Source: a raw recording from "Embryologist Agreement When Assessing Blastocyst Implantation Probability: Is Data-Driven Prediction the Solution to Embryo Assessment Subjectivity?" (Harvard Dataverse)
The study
The deposit holds 143 transmitted-light time-lapse recordings, each of one human IVF embryo. Its spreadsheets show that embryologists and a model graded the videos for implantation probability, and that three embryologists gave morphology scores. There are no treatment or control groups. This embryo's grades and outcome are not given here.

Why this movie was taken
It is one recording of many, collected for embryo assessment and not chosen for any particular event; it may be uneventful. One living embryo lies in a round culture microwell of a time-lapse incubator (EmbryoScope-type, inferred). Grey is label-free transmitted light at one focal plane; the large ring is the well wall. There are no fluorescent markers. 469 frames, about 15 min apart with slightly uneven spacing, run from 1.5 h to 118.5 h on the instrument's clock (zero not stated; inferred: insemination). Frame 100 = 26.1 h, 200 = 51.1 h, 300 = 76.2 h, 400 = 101.2 h. Pixel size, insemination method and culture conditions are unknown; no stimulus is recorded. The video was compressed, shrunk from 500 to 360 px, given one fixed contrast and not registered; corner labels are blanked. Abrupt whole-field shifts in position, focus or brightness are probably instrumental.

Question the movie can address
What visible changes does this embryo undergo during culture, and when?

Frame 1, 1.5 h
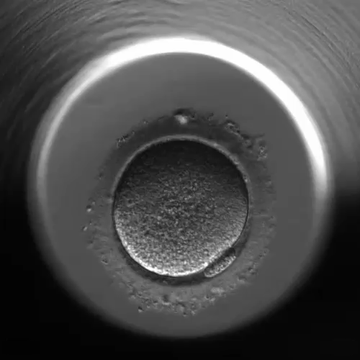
The system is a single human egg, very early in IVF culture, still one cell and probably just inseminated. Its granular cytoplasm holds the maternal mRNAs, proteins and mitochondria that, from other work, run the first cleavages until the embryo's own genome takes over, mainly around the 4- to 8-cell stage. The zona pellucida, a thick glycoprotein coat, encloses it, and the ragged granular material on the zona's outer face is probably remnant cumulus or corona cells. In the narrow perivitelline space between egg and coat sits a flattened, granular polar body, so the oocyte has finished meiosis I.

Only one polar body is evident and no pronuclei can be seen. That fits an egg arrested at metaphase II or one newly activated by sperm, since second polar body release and pronuclear formation normally take several more hours; a body outside this focal plane could be missed. The frame therefore cannot show that fertilization has occurred. The egg is round and fills most of its coat, with no sign of fragmentation.

Over five days, the recording can test whether this cell forms pronuclei, cleaves, compacts and pumps fluid into a blastocyst cavity, and when. Unlabelled light reports shape and texture, not gene activity or chromosome content.

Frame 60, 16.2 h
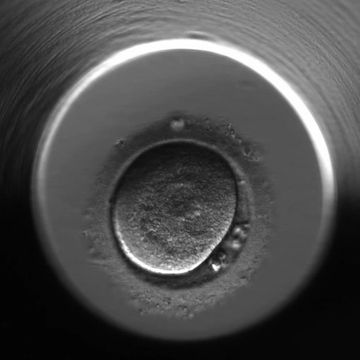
The egg has very probably resumed and completed meiosis II. At 3.5 h a small body appears at the egg's own surface, well clear of the first polar body, and by 4.0–4.2 h it lies as a compact body beside it, where the egg's surface is flattened. In human eggs, sperm-triggered calcium oscillations release the metaphase arrest, and an off-centre spindle then expels one chromatid set with little cytoplasm. Emergence from the egg at a separate site makes this body most likely the second polar body rather than a fragment of the first.

The egg also draws back from its coat, mostly by 9 h, which widens the perivitelline space around the polar bodies. Cortical contraction and fluid or volume shifts after activation may both contribute. The new body looks rounded at 9–11 h and broken into several pieces by 13.8 h; second polar bodies in other human zygotes may stay still, crawl, shrink or fragment (PMC11989818).

From about 9 h the central cytoplasm loses its even grain, and by 16.2 h it holds faint curved outlines and bright spots. Pronuclei with nucleolar precursors are plausible, but their borders are too indistinct to count, so normal two-pronuclear fertilization is unproven. The egg remains uncleaved.

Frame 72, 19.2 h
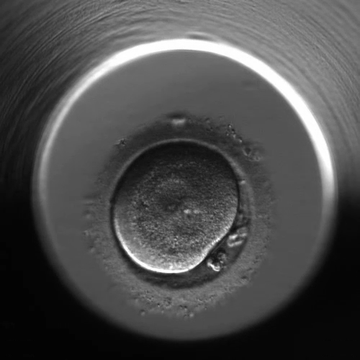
The egg stays at the one-cell stage, probably a zygote in its pronuclear phase, when the parental genomes would replicate and move together before the first mitosis. The main support is modest. Bright spots in the central cytoplasm, scattered along an oblique band at 16.2–16.8 h, sit in a short, tighter row by 19.2 h, with a faint arc persisting above them. In human zygotes, nucleolar precursor bodies often line up where two pronuclei meet, so this row may mark such a contact. Clustered organelles could look similar, and no complete pronuclear border is visible, so a count is still not possible.

The granular cytoplasm also seems to pull inward, leaving a smoother cortical rim, clearest opposite the polar bodies. In other zygotes, microtubules gather mitochondria around the pronuclei and produce such a halo.

The upper polar body keeps changing shape, from lobes to a loop to elongated pieces, consistent with degeneration. The egg surface beside the lower one becomes slightly concave by 19.2 h, but there is no cleavage furrow.

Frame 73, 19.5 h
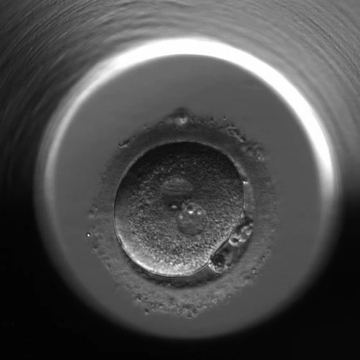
The egg is now clearly a zygote in its pronuclear phase. One round, smooth pronucleus with a complete border lies in the central cytoplasm, excluding the granular organelles. Several bright bodies, probably nucleolar precursors, sit at its edge facing the faint arc noted earlier. A sharp focus change between frames explains why it appears so suddenly; it most likely formed hours before.

That arc now looks like the cap of a smooth oval area, with another bright spot between it and the clear pronucleus. This is probably a second pronucleus lying partly out of focus, with its nucleolar precursors also turned toward the contact zone. In human zygotes, chromatin and nucleolar precursors often cluster at this interface before the first mitosis, which helps both genomes join one spindle. The second border is incomplete, so two-pronuclear fertilization is likely but not proven.

The upper polar body resolves into several rounded pieces, supporting fragmentation. The zygote remains undivided.

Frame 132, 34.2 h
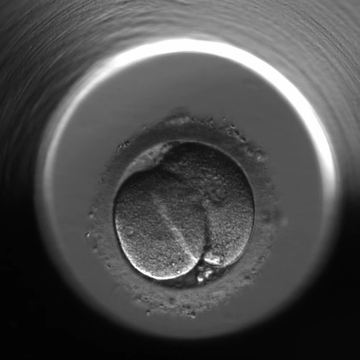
The zygote has completed its first mitotic division and is now a two-cell embryo. Before that, the suspected second pronucleus resolves: from about 20.2 to 21.8 h two similar round pronuclei lie side by side, with nucleolar precursors clustered where they meet. With two polar bodies, this supports normal two-pronuclear fertilization, although chromosome content is not visible. Both pronuclei fade together at 22.0 h and are gone by 22.2 h, without a change of focus, so their envelopes have broken down for spindle assembly. Two blastomeres follow by 24.5 h. An actomyosin ring would have split the cytoplasm, though the furrowing itself falls between frames. The cleft opens at the polar body remnants, which now lie in it. The two lines across the embryo are probably the overlapping edges of two tilted cells, not a third cell.

From 27.0 to 31.8 h the blastomeres press together, as interphase cells often do after cleavage. A round, speckled body, very probably a nucleus, is clear in one cell from about 31.8 to 33.2 h. By 34.2 h it is less distinct, the other cell's cytoplasm looks even, and both cells have rounded apart again. They may be entering the second mitosis, but neither has a furrow.

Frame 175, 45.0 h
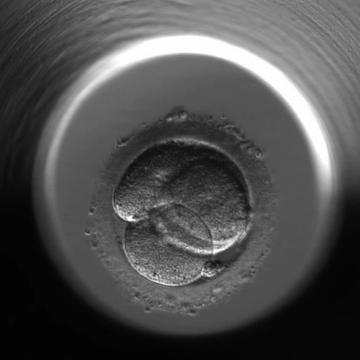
The embryo has gone through its second round of cleavage, and its blastomeres divided out of step. By 36.0 h it has three cells: the blastomere that filled one side at 34.2 h has split in two, while its larger sister is still whole. The sister follows about 45 minutes later. Between 36.5 and 36.8 h a new boundary crosses its whole territory, and by 37.0 h a notch cuts its outer edge. This supports the earlier suspicion that the rounded cells were nearing mitosis. Overlapping contours then shift as the cells repack, and from 39.5 h a round cell lies over another. Four cells by about 37 h is the best reading, though the overlap prevents a firm count.

The arrangement then holds almost steady to 43.2 h, consistent with interphase, when cells would replicate DNA and, as in other human embryos, begin major genome activation. By 45.0 h the cell beside the polar body remnants has rounded up, its outline now complete across its neighbour, and the notch between the cells opposite has smoothed out. Cortical tension or repacking could cause this; premitotic rounding is possible, but no new furrow is visible.

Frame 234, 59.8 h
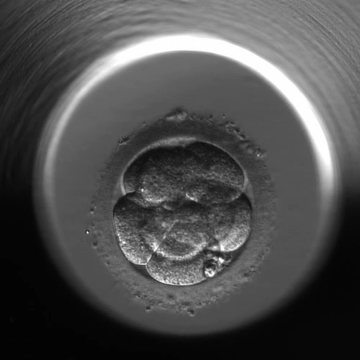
The embryo has gone through most or all of its third cleavage round, again out of step. By 46.8 h the blastomere beside the polar body remnants is two cells meeting at a new cleft, so its rounding at 45.0 h was probably premitotic. By 47.5 h a new cleft also partitions its upper neighbour. A large cell lying over the others stays whole, rounds up fully by 48.2–49.0 h and is replaced by two smaller cells at 49.5 h. At least six cells are distinguishable, and overlapping contours make about eight plausible. The cells shrink within an embryo of similar overall size, as expected when cleavage partitions existing cytoplasm without growth.

From 50.0 to 59.8 h no further division is clear, which fits a long interphase in which the embryo's own transcription normally increases. The cells settle against one another and the central gap narrows, probably through adhesion and repacking. Their scalloped outlines show that compaction has not occurred. The polar body remnants persist, without obvious new fragmentation of the blastomeres.

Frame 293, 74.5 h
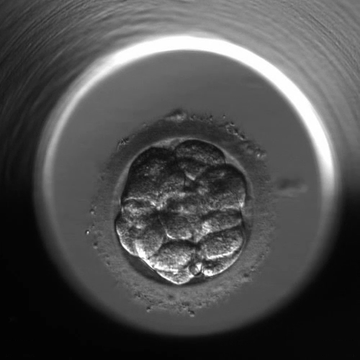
The embryo has left its long interphase and entered a rapid fourth cleavage round. From 59.8 to 67.0 h the blastomeres hold their arrangement, apart from slow shifts at their contacts, so the pause since about 50 h looks like a long cell cycle rather than arrest. Major genome activation usually occurs around this stage, but these images cannot show transcription.

From about 68 h a blastomere on the side away from the polar body remnants rounds up and reaches over its neighbours, probably because cortical tension rises before mitosis. It divides between 69.2 and 69.5 h: a smaller round cell remains at the edge and a second cell appears in the embryo's centre. The others follow one by one. New boundaries split the lowest cell by about 70.5 h, cells at the opposite pole from 71.5 to 72.0 h, and the large cell beside the remnants, whole until 72.5 h, by 73.0 h. Divisions are thus staggered, but clustered within about five hours. At least a dozen cells is plausible, though overlap prevents a firm count.

The cells now pack more closely, perhaps as adhesion begins to rise, but distinct boundaries and a lobed outline show that compaction is not complete. No cavity is visible.

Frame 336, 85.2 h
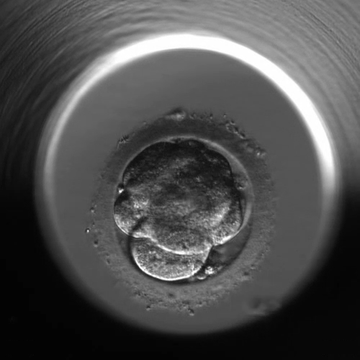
The embryo compacts into a morula, then partly loosens. From 76.2 to 78.0 h the blastomeres flatten against one another, and by 80.0 h most of their boundaries fade. By 81.8 h they form one nearly smooth, round mass that has pulled away from the coat beside the polar body remnants. In human embryos, rising actomyosin tension at the cells' outer surfaces probably drives this change, while E-cadherin adhesion holds the contacts. The cells have not fused; their borders are simply hard to resolve. A few tiny bodies now lie around the rim, perhaps fragments left outside the mass.

At 83.5 h a cell or small group bulges beside the polar body remnants. By 85.2 h it is rounded behind a sharp cleft, and the flanks bulge too. Such decompaction is common: about 60% of human morulae in one time-lapse series loosened and recompacted, though only 28.5% of those did so with further cell division (PMC9883889). Because several sites loosen here, rounding for a fifth cleavage round is plausible but not established. Extrusion of a blastomere that had already joined the morula is the alternative, and re-incorporation would argue against it. No cavity is visible.

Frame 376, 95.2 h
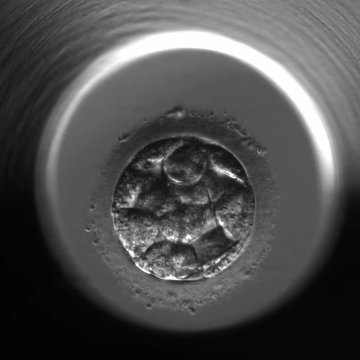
The embryo has recompacted and begun to cavitate, becoming an early blastocyst. The group bulging beside the polar body remnants shrinks and blurs from about 86 h as neighbouring cells spread across its base. It is a pale cap at 87.5–88.0 h and has gone by 88.5 h, leaving the mass nearly smooth there. This favours re-incorporation over extrusion, though the blurring means part could have moved out of focus. A brief cleft opens on another flank at about 90 h, and by 92.0 h small cell outlines reappear, consistent with a further cleavage round that cannot be counted.

Small angular gaps appear between cells at 92.0–93.5 h. By 95.2 h there are clear spaces, the largest near the polar body remnants, and the embryo has swollen to fill its coat. This combination points to fluid accumulation rather than simple loosening. In mammalian embryos, outer cells seal tight junctions and pump sodium inward; water follows, and pressure can pry contacts apart into pockets that later merge. The round cell at the opposite side may be mitotic or freed by fluid. No inner cell mass can yet be assigned.

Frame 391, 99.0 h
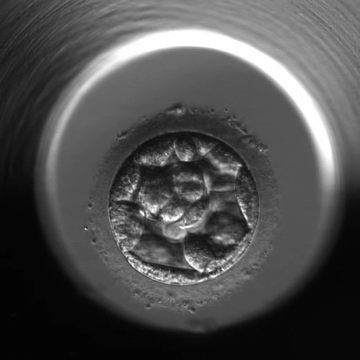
The early blastocyst is pumping fluid faster than it leaks, and its separate pockets are rearranging around a central cell cluster while outer cells divide. Three rounded cells divide within about an hour. The round cell noted at 95.2 h and one at the lower wall are each replaced by smaller profiles by 95.8 h, and a large cell on one flank gives way by 96.5 h to a wall-hugging cell and a smaller inner one. Daughter cells crowd the first clear space, near the polar body remnants, which is largely closed by 96.5 h. Another opens beside it between the cluster and the wall, and is the widest by 99.0 h.

The embryo's outline is uneven from 96.5 to about 97.5 h, perhaps from these divisions or a small fluid loss, but is smooth again by 98.5 h. Over the whole interval it widens by roughly 4–5%, pressing on its coat. Outer cells change from bulging to flattened, consistent with an early trophectoderm stretched by pressure.

Thin bridges cross the fluid from the cluster to the wall, probably contacts not yet pulled apart. The cluster is a candidate inner cell mass, but could include trophectoderm seen face-on. The smooth, rounded body beside it may be a bleb or an out-of-focus cell.

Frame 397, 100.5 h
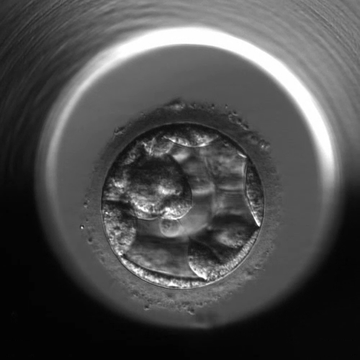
The blastocyst is now expanding quickly, with fluid intake clearly ahead of leakage. Its diameter grows by about 7–8% in 1.5 h, steadily and with no collapse. If it is roughly spherical, that means nearly a quarter more volume. The zona narrows as the embryo pushes outward, so internal pressure is probably stretching the coat. Outer cells yield too: the bulging cell at the embryo's upper wall flattens into a lens, as expected for trophectoderm held together by tight junctions under load.

The central cluster ends up against one flank, leaving a wider cavity on the other side. Its separate lobes merge into a smoother, rounded mass by 99.8–100.2 h, probably through adhesion and surface tension. This strengthens its case as the inner cell mass, though lineage is not visible. Bridges and partitions still cross the cavity, so its pockets have not fully joined. The small round body stays beside the cluster with a sharper rim; it could be a bleb, vesicle or excluded fragment.

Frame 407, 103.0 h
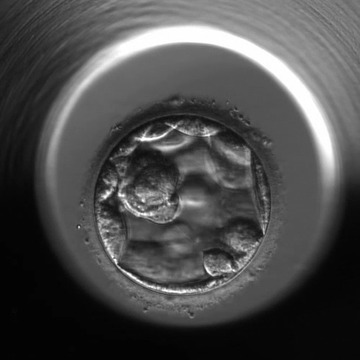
The blastocyst keeps expanding without collapsing, though more slowly. Its diameter grows by about 8% over 2.5 h, roughly a quarter more volume, while the zona thins further. The rim cells flatten, most clearly the lens-shaped cell opposite the cluster, as expected for trophectoderm stretched by fluid pressure.

A contact bridging the cavity gives way. From 101.0 to 102.5 h a straight, apparently taut strand links a lobe of the cluster to a cone-shaped cell on the far wall. By 103.0 h it is gone and that cell has rounded against the wall. Expansion probably pulled the adhesion apart and let the cell recoil, though premitotic rounding could also break it. The large faint arc across the cavity fades in the same step, so fluid pockets may have joined; a focus shift could contribute.

The candidate inner cell mass tightens into a smaller, rounder body with one side lobe. The small round body beside it disappears by 101.0 h, which would fit a retracted bleb, but it may have left focus.

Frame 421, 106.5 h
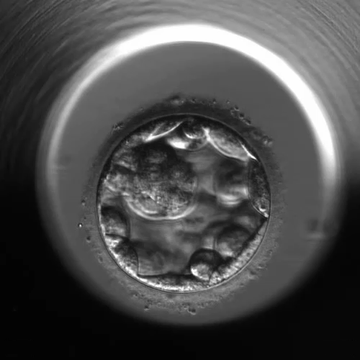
The blastocyst fills, abruptly deflates in part, then starts to refill. Its diameter grows by about 3–4% to 104.8 h, then falls by about 6%, nearly all of it between 105.0 and 105.2 h. If it is roughly spherical, that is about a sixth of its volume lost within about 15 minutes. The well around it does not change, so this is not a focus jump. Clinically this would count as a contraction rather than a collapse, which means losing more than half the volume (PMC6993169). The embryo stays against its coat and regains only a little width by 106.5 h. Such speed suggests leakage through a briefly opened junction, perhaps with trophectoderm contraction, rather than a slower pump. Rim cells bulge more afterwards, as expected when tension drops.

A trophectoderm cell on the flank below the cluster divides: it rounds up at 103.5–104.2 h and two cells lie there by 104.5 h. Mitotic remodelling of its junctions may have helped cause the leak, but timing alone cannot show this.

The candidate inner cell mass absorbs its side lobe before the deflation, probably through adhesion, and broadens in step with it, fitting relaxed stretch. The cell freed from the broken strand stays rounded for over three hours, which favours recoil over premitotic rounding.

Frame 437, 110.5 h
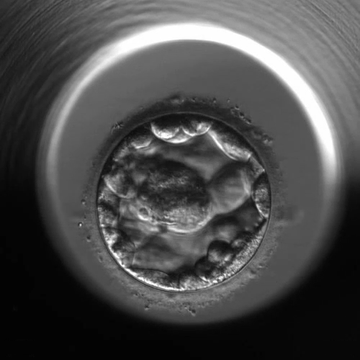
The blastocyst is adding trophectoderm cells without expanding: its diameter is steady within about 1% over four hours, so the refill suspected at 106.5 h has stalled. Fluid pumping and leakage must be nearly balanced, perhaps because repeated divisions keep remodelling the tight junctions, though the frames cannot show this.

At 107.8 h a thin, stretched wall cell opposite the cluster has become two domes with a cleft between them, and a thickened cell on the adjacent flank gives way to two smaller profiles. Both fit division. The cell freed from the strand stays whole near the first pair, doming, turning cone-shaped at about 108.5 h and rounding again by 109.0 h. Smaller cells occupy its place by 109.5–110.5 h, so it probably divided then. Some six hours of rounding is far longer than one mitosis, which fits recoil first and division later. Wall cells near the cluster also turn scalloped by 110.5 h.

The candidate inner cell mass broadens into an oval reaching farther into the cavity. A smooth, pale body now appears to link it to the far wall, perhaps a stretched trophectoderm cell or merely one overlapping in depth.

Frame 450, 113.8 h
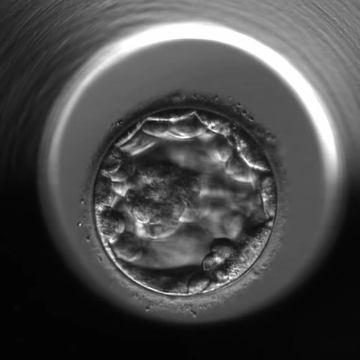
The blastocyst resumes expanding, so fluid pumping again outpaces leakage. Its diameter changes by only about 1% to 112.0 h, then grows another 4–5% by 113.8 h, the coat thinning with it. If it is roughly spherical, that is about a sixth more volume over the whole interval, mostly in the last two hours. The trophectoderm along the lower wall flattens into a smooth edge, and cells opposite draw into angular, taut profiles, as expected under rising pressure.

Wall cells keep dividing during this expansion. A large rounded cell on the flank below the candidate inner cell mass at 112.8 h is replaced by two smaller ones by 113.2 h. The pale body linking that mass to the far wall rounds up at 111.5 h, and by 112.0 h smaller, blurred profiles lie there; division is plausible, but detachment or defocus could look similar.

The candidate inner cell mass reaches less far into the cavity, and rounded cells show along its margin, perhaps through repacking, division or tilt.

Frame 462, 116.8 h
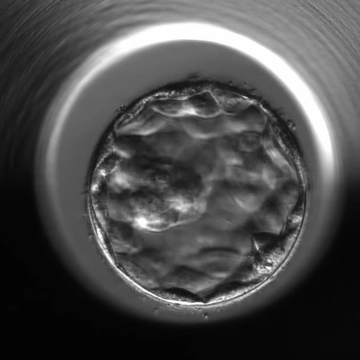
The blastocyst enters its largest sustained expansion so far, with fluid pumping well ahead of leakage. Its diameter grows by about 18% in three hours with no visible collapse. If it is roughly spherical, that adds around 60% to its volume. The zona stretches to a thin shell but shows no breach, so hatching has not begun.

The trophectoderm yields to this pressure. The domed wall cells beside the candidate inner cell mass thin into a narrow rim, and a rounded cell on the opposite flank becomes angular with fine, straight lines by 115.8 h. The two rounded bodies beside the thick granular wall cell are drawn into a spiked shape by 115.8–116.2 h, suggesting that they are attached cells pulled at their contacts, not loose fragments. Faint polygonal outlines across the cavity are probably trophectoderm seen face-on.

The candidate inner cell mass stays cohesive against its flank. A small rounded cell at its margin at 114.2 h blends in, leaving a smoother lower edge, probably through adhesion, though focus could contribute.

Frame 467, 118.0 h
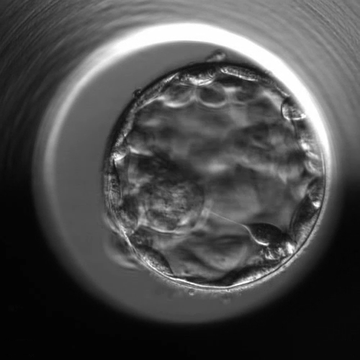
The blastocyst's rapid expansion levels off: its diameter gains only about 2–3% by 117.2 h, then holds within measurement error. Pumping and leakage may be near balance, or the shell may be yielding. From 117.5 h a blurred, lobed body appears outside the thin zona beside the candidate inner cell mass and enlarges by 118.0 h, as the embryo shifts away from that side. This could be trophectoderm herniating through a breach, the start of hatching, but no gap is resolved, and the shift may be rolling that brings attached debris into view. Many wall cells become more domed from 117.5 h, fitting lower tension or a changed viewing plane.

The candidate inner cell mass rounds into a compact, smooth-edged ball, probably through adhesion and cortical tension. A spiked cell on the opposite wall becomes teardrop-shaped, its tip drawn into a taut strand toward the mass from 117.0 h. This supports the earlier reading of an attached cell under tension. A short segment visible at 116.8 h suggests the strand already existed; similar cytoplasmic strands are known in human blastocysts.

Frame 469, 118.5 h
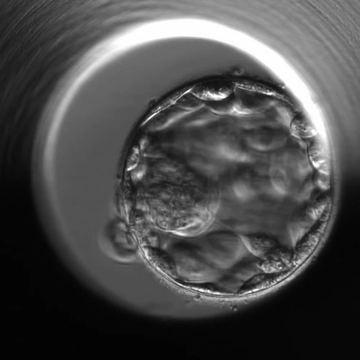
The blastocyst is probably beginning to hatch. The lobed body outside the zona, beside the candidate inner cell mass, has become a rounder, better-defined bulge by 118.5 h, with granular material inside and its base against the coat. This strengthens the case for trophectoderm herniating through a small breach over loose debris. Neither a gap nor continuity with the wall is resolved, however, and rolling or focus could still alter its apparent size.

Meanwhile the blastocyst's diameter falls by about 3%, mostly by 118.2 h, or roughly 8% of its volume if spherical. Wall cells stay domed, consistent with lower pressure, and a slight leak or fluid and tissue moving outward could explain it. The strand to the inner cell mass fades but remains faintly traceable, and its teardrop cell looks broader and more granular, fitting relaxation or a changed plane.

The candidate inner cell mass remains one cohesive, smooth-edged ball. The recording ends before hatching can be confirmed.

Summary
A human egg used its maternal stores to start development, then built a fluid-pumping epithelium around a cohesive cell cluster. A probable second polar body emerged at 3.5 h, and two pronuclei lay side by side at 20.2–21.8 h. Both had gone by 22.2 h and two cells were present by 24.5 h. Asynchronous cleavage gave three cells by 36.0 h, probably four by 37 h and about eight by 50 h. After a long interphase, another cleavage round ran from 69.5 to 74.5 h. The cells compacted by 81.8 h, loosened at 83.5–85.2 h, and were nearly smooth again by 88.5 h. Fluid spaces were clear by 95.2 h. The presumed trophectoderm then pumped against leakage and zona resistance: from then, diameter grew about 1.5-fold by 118.5 h, with an abrupt partial deflation at 105.0–105.2 h, a stall to about 112 h and rapid expansion to 116.8 h. The candidate inner cell mass rounded up, and hatching probably began from 117.5 h.

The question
The movie answers this clearly for the overall sequence and partly for its details. The embryo went from one cell (1.5 h) through a two-pronuclear stage (clear at 20.2–21.8 h), two cells (24.5 h), three (36.0 h), probably four (37 h) and further cleavage to a compacted morula (81.8 h), early blastocyst (95.2 h) and expanded blastocyst (116.8 h). Exact counts beyond three cells are uncertain because blastomeres overlap. Two pronuclei and two polar bodies support normal fertilization by form, but not normal chromosome content. Hatching is probable from the bulge at 117.5–118.5 h, but no zona breach is resolved. Genome activation, cell lineage, chromosome content and implantation potential cannot be read from these unlabelled images of one embryo.

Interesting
1. Compaction reversed at several sites (83.5–85.2 h), then recovered. Mitotic rounding could have loosened the cells; lasting extrusion is less likely because the bulge went back. In one series about 60% of human morulae did this, but only 28.5% of those with further division (PMC9883889), so the reversal is clear and the cause weakly supported. Chromatin and membrane imaging in research embryos would show whether bulging cells divide and rejoin.

2. A trophectoderm cell divided by 104.5 h, just before the blastocyst lost about a sixth of its estimated volume within about 15 minutes (105.0–105.2 h). More divisions accompanied the later stall. Mitosis may open tight junctions, but confidence is low: expansion also resumed during division. Fluorescent dextran leakage and labelled ZO-1, compared around many divisions, would test this.

3. Taut strands joined the cluster to wall cells; one vanished by 103.0 h and another was prominent from 117.0 h. Such strings were seen in 81% of human embryos in one series, where vesicles appeared to move along them (PMC10366360). They may be stretched contacts or active projections. Tension is likely, function unknown. Three-dimensional membrane and F-actin imaging with laser cutting would test recoil, and following cut embryos would test function.

